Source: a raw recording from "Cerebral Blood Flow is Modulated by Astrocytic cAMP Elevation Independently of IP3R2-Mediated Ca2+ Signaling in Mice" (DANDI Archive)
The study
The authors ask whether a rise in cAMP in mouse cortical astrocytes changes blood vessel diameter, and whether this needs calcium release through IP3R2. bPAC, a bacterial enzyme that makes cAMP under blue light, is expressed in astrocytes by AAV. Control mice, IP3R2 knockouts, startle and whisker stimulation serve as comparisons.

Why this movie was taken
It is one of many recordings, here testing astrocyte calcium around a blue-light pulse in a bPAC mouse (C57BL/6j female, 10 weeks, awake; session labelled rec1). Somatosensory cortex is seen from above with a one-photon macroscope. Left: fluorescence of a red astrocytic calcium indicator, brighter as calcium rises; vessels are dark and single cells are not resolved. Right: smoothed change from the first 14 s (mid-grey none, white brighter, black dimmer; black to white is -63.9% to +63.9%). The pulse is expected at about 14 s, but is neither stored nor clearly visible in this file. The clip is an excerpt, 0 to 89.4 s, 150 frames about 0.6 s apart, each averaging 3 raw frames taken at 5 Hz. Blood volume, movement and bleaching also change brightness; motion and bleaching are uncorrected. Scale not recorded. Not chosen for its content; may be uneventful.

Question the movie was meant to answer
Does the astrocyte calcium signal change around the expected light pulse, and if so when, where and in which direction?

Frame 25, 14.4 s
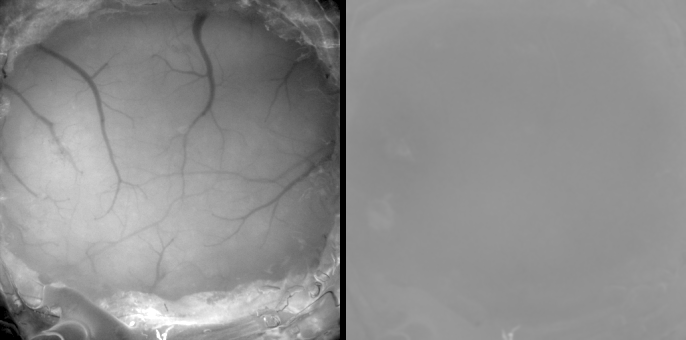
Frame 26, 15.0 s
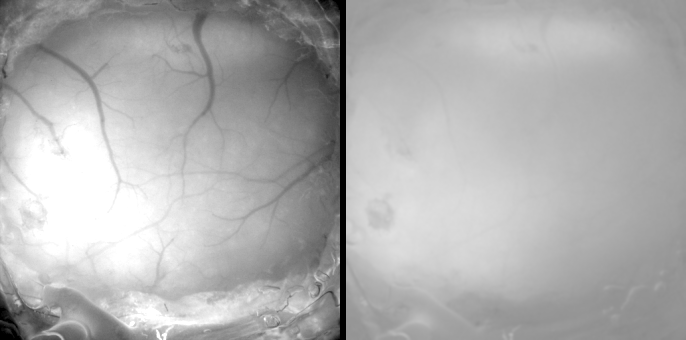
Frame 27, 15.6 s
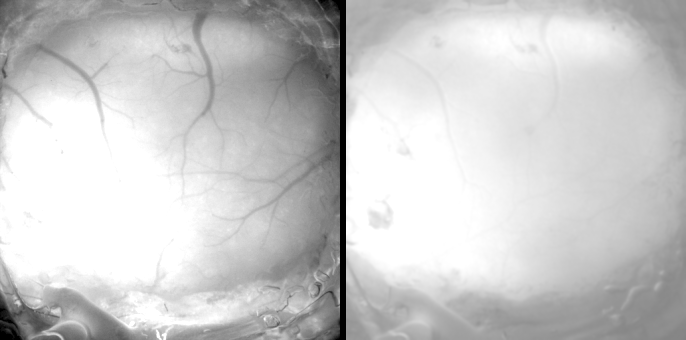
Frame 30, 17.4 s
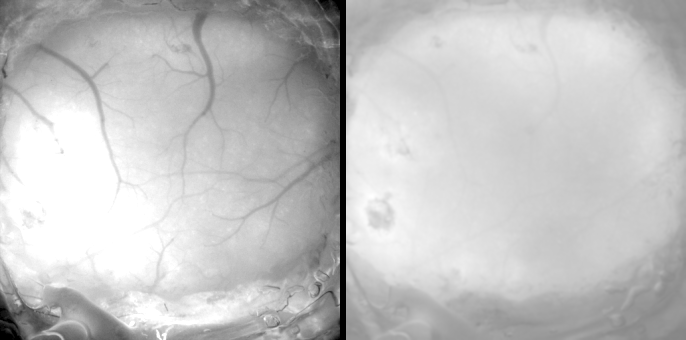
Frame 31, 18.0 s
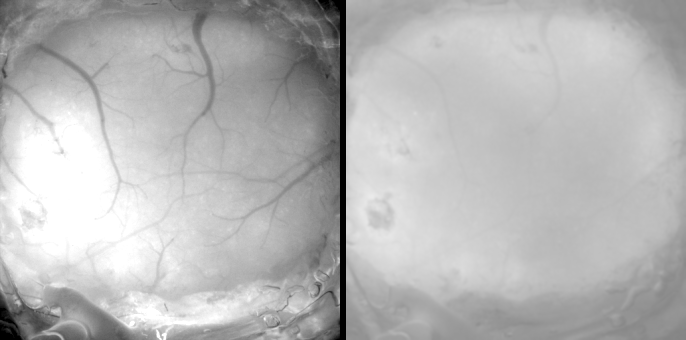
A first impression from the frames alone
Most of the calcium response is over within about 6 s, probably sooner than cAMP made by bPAC would clear. Frames and measured notes: steep growth is under way by 15.0 s, the peak comes at 15.6 to 16.2 s over most cortex, and the centre is back near 13% by 20.4 s, followed by a slow tail of tens of seconds. Established knowledge: bPAC remains active for seconds to tens of seconds after light, and cAMP removal is also slow. Inference: calcium may follow the rise of cAMP, or a threshold crossing, rather than its level, with store depletion, IP3R inactivation or fast adaptation ending the main response; the tail may be the part that follows lingering cAMP. The onset within about 1 s is also fast for a purely cAMP-dependent cascade, so a fast intermediate such as released ATP, or a sensory or arousal component, deserves testing.

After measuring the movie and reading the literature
Light-evoked astrocyte calcium spike fades, leaving a tail
In all four recordings opened (three mice) in which light switched on a cAMP-making enzyme in mouse brain astrocytes, the calcium signal jumped within one to three seconds and lost half to three quarters of its height by about six seconds after light onset, but a weak tail lasting tens of seconds held roughly half or more of the total signal.

No cAMP recording, IP3R2 knockout or drug test was available, so the claim that calcium ends sooner than cAMP is untested here. What can be checked is the calcium time course.

The fast peak and fall are present in 4 of 4 bPAC movies (three mice) and 0 of 2 control movies, which are probably one mouse. In the main movie fluorescence rises 60% over the pre-pulse level, peaks at 16.2 s and has a third of its height left at 20.4 s. The other three keep 0.36 to 0.46. Across four choices of zero level the range is 0.25 to 0.51, so "most is over within 6 s" is marginal in rec_16130120.

Three details change. Blue light does leak into this file: the step at 14.4 s is about 900 raw units against an even 645 in controls, so the earliest onset is partly optical, and the steep rise is at 15.0 to 15.6 s. The bright left side clips, though unclipped pixels agree. And the response is over only in height. The tail after 20.4 s holds 0.57 to 0.72 of the area to 60 s in all four movies. With later spontaneous events cut away it holds 0.47 to 0.69: above half on every zero level in three movies, and on three of four in the main one.

The fall needs no special explanation. To its shoulder it halves in 1.9 to 2.25 s, inside the range of 28 spontaneous events (0.75 to 2.73 s). Against this, it is slower than at least 15 of the 19 spontaneous events in bPAC movies, and measured to the pre-pulse level it is longer than almost all 28. It is therefore within the usual range but at its slow end, which leaves room for a contribution from cAMP.

Is calcium faster than cAMP? In cultured neurons a bPAC-driven cAMP-gated current peaked at 1.2 s and halved in 10 s. The slow half supports the reader; the quick peak weakens the argument that the onset is too fast for cAMP. Noradrenaline evokes a similar transient plus plateau in olfactory bulb astrocytes, but there beta-receptor cAMP signals were calcium-independent.

Photoswitching of red indicators and arousal are made unlikely by the controls, whose indicator is not named and which had fired spontaneously shortly before the pulse. Vessel widths were inconclusive.

Averaging three frames hides kinetics below 0.6 s but cannot create this shape. The source paper was not found and very probably plots the response. The nearest paper opened already reports distinct calcium and cAMP time scales in cortical astrocytes under noradrenaline. What may be new is only the time course when cAMP itself is the trigger.

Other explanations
1. Calcium follows cAMP itself, if cAMP falls fast in these cells, with residual cAMP as the tail (about 20%). Seen for: peak time fits the bPAC cAMP-gated current; the evoked fall is slower than most spontaneous events. Against: half-decay of 10 s in neurons, though cell type, sensor and temperature differ. Untested here.
2. Optical: photoswitching of an mApple-type red indicator, or indicator or tag fluorescence excited by blue (about 5% as main cause; likely contributor at 14.4-15.0 s). For: such indicators brighten without calcium under blue light; frame-25 excess scales with fluorescence. Against: no post-pulse rise in 2 of 2 control movies. Weak point: indicator identity and matched expression are not recorded, and the controls are probably one mouse.
3. Arousal or light seen by the mouse (about 5%). For: spontaneous events have comparable kinetics. Against: no response in 2 of 2 control movies. Weak point: both controls had a spontaneous event peaking 3-5 s before the pulse and could have been refractory; but rec_16130128 had one peaking at 9.6 s and still responded.
4. Blood volume shapes the trace (under 5% as main cause). Widening vessels would darken the signal and hasten the fall. Vessel width was inconclusive: one vessel in mouse Ca4 seems about 7% (main) and 13% (rec_16130055) narrower after the pulse, another in the same mouse 1-3% narrower, those in rec_16130120 unchanged, and the measure failed in rec_16130128. Narrowing is opposite to this rival but confounded by brightness.
5. Secondary transmitter such as ATP: compatible with the best explanation, untested.

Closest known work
Nearest opened: PMC6981284 (passages), calcium and cAMP in mouse cortical astrocytes in vivo on distinct time scales, with short noradrenergic stimulation giving calcium without cAMP. Same: brief astrocyte calcium against slower cAMP in vivo. Differs: noradrenaline is the trigger, not cAMP. What is left as new: the time course (spike about 2 s half-fall, tail of tens of seconds) when cAMP synthesis itself is the trigger, unless the unread source paper reports it.
PMC13355343 (passages): olfactory bulb astrocytes; transient plus plateau calcium to noradrenaline. Differs: receptor drive; beta-receptor cAMP signals were calcium-independent and calcium came through alpha receptors only, which is in tension with cAMP driving calcium.
PMC8522238 (passages): bPAC in neurons, cAMP-gated current peak 1.2 s, half-decay 10 s; no astrocytes, no calcium.
PMC12554215 (passages): red-light cyclase in cortical astrocytes raises blood flow; potentiation persists without IP3R2. No astrocyte calcium kinetics in the passages read.
PMC4846379 (passages): blue-light photoswitching of mApple red indicators.
PMC10487464 (search abstract only): optogenetic Gq calcium in astrocytes does not cause local flow change.

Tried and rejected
Movement: at most 0.2 px in any movie, too small. Leak as the whole response: controls are below the pre-pulse level from 15.6 s until the next event. Clipping: never-clipped pixels give the same result. Bleaching as the cause of the fall: slow drifts in controls cannot give a 2 s fall. Projection, averaging or excerpting: three raw frames are averaged, which blurs kinetics below about 0.6 s but cannot create the fall or tail; the change panel is smoothed in space, so no cellular claim is made; the clip ends at 89.4 s and starts 14 s before the pulse, so the tail depends on the zero level, tested four ways. Vessel width: inconclusive, not used. Withdrawn from the first draft: that the fall EQUALS that of spontaneous events; it is within their range but slower than most. A check crashed and was rerun as a check.

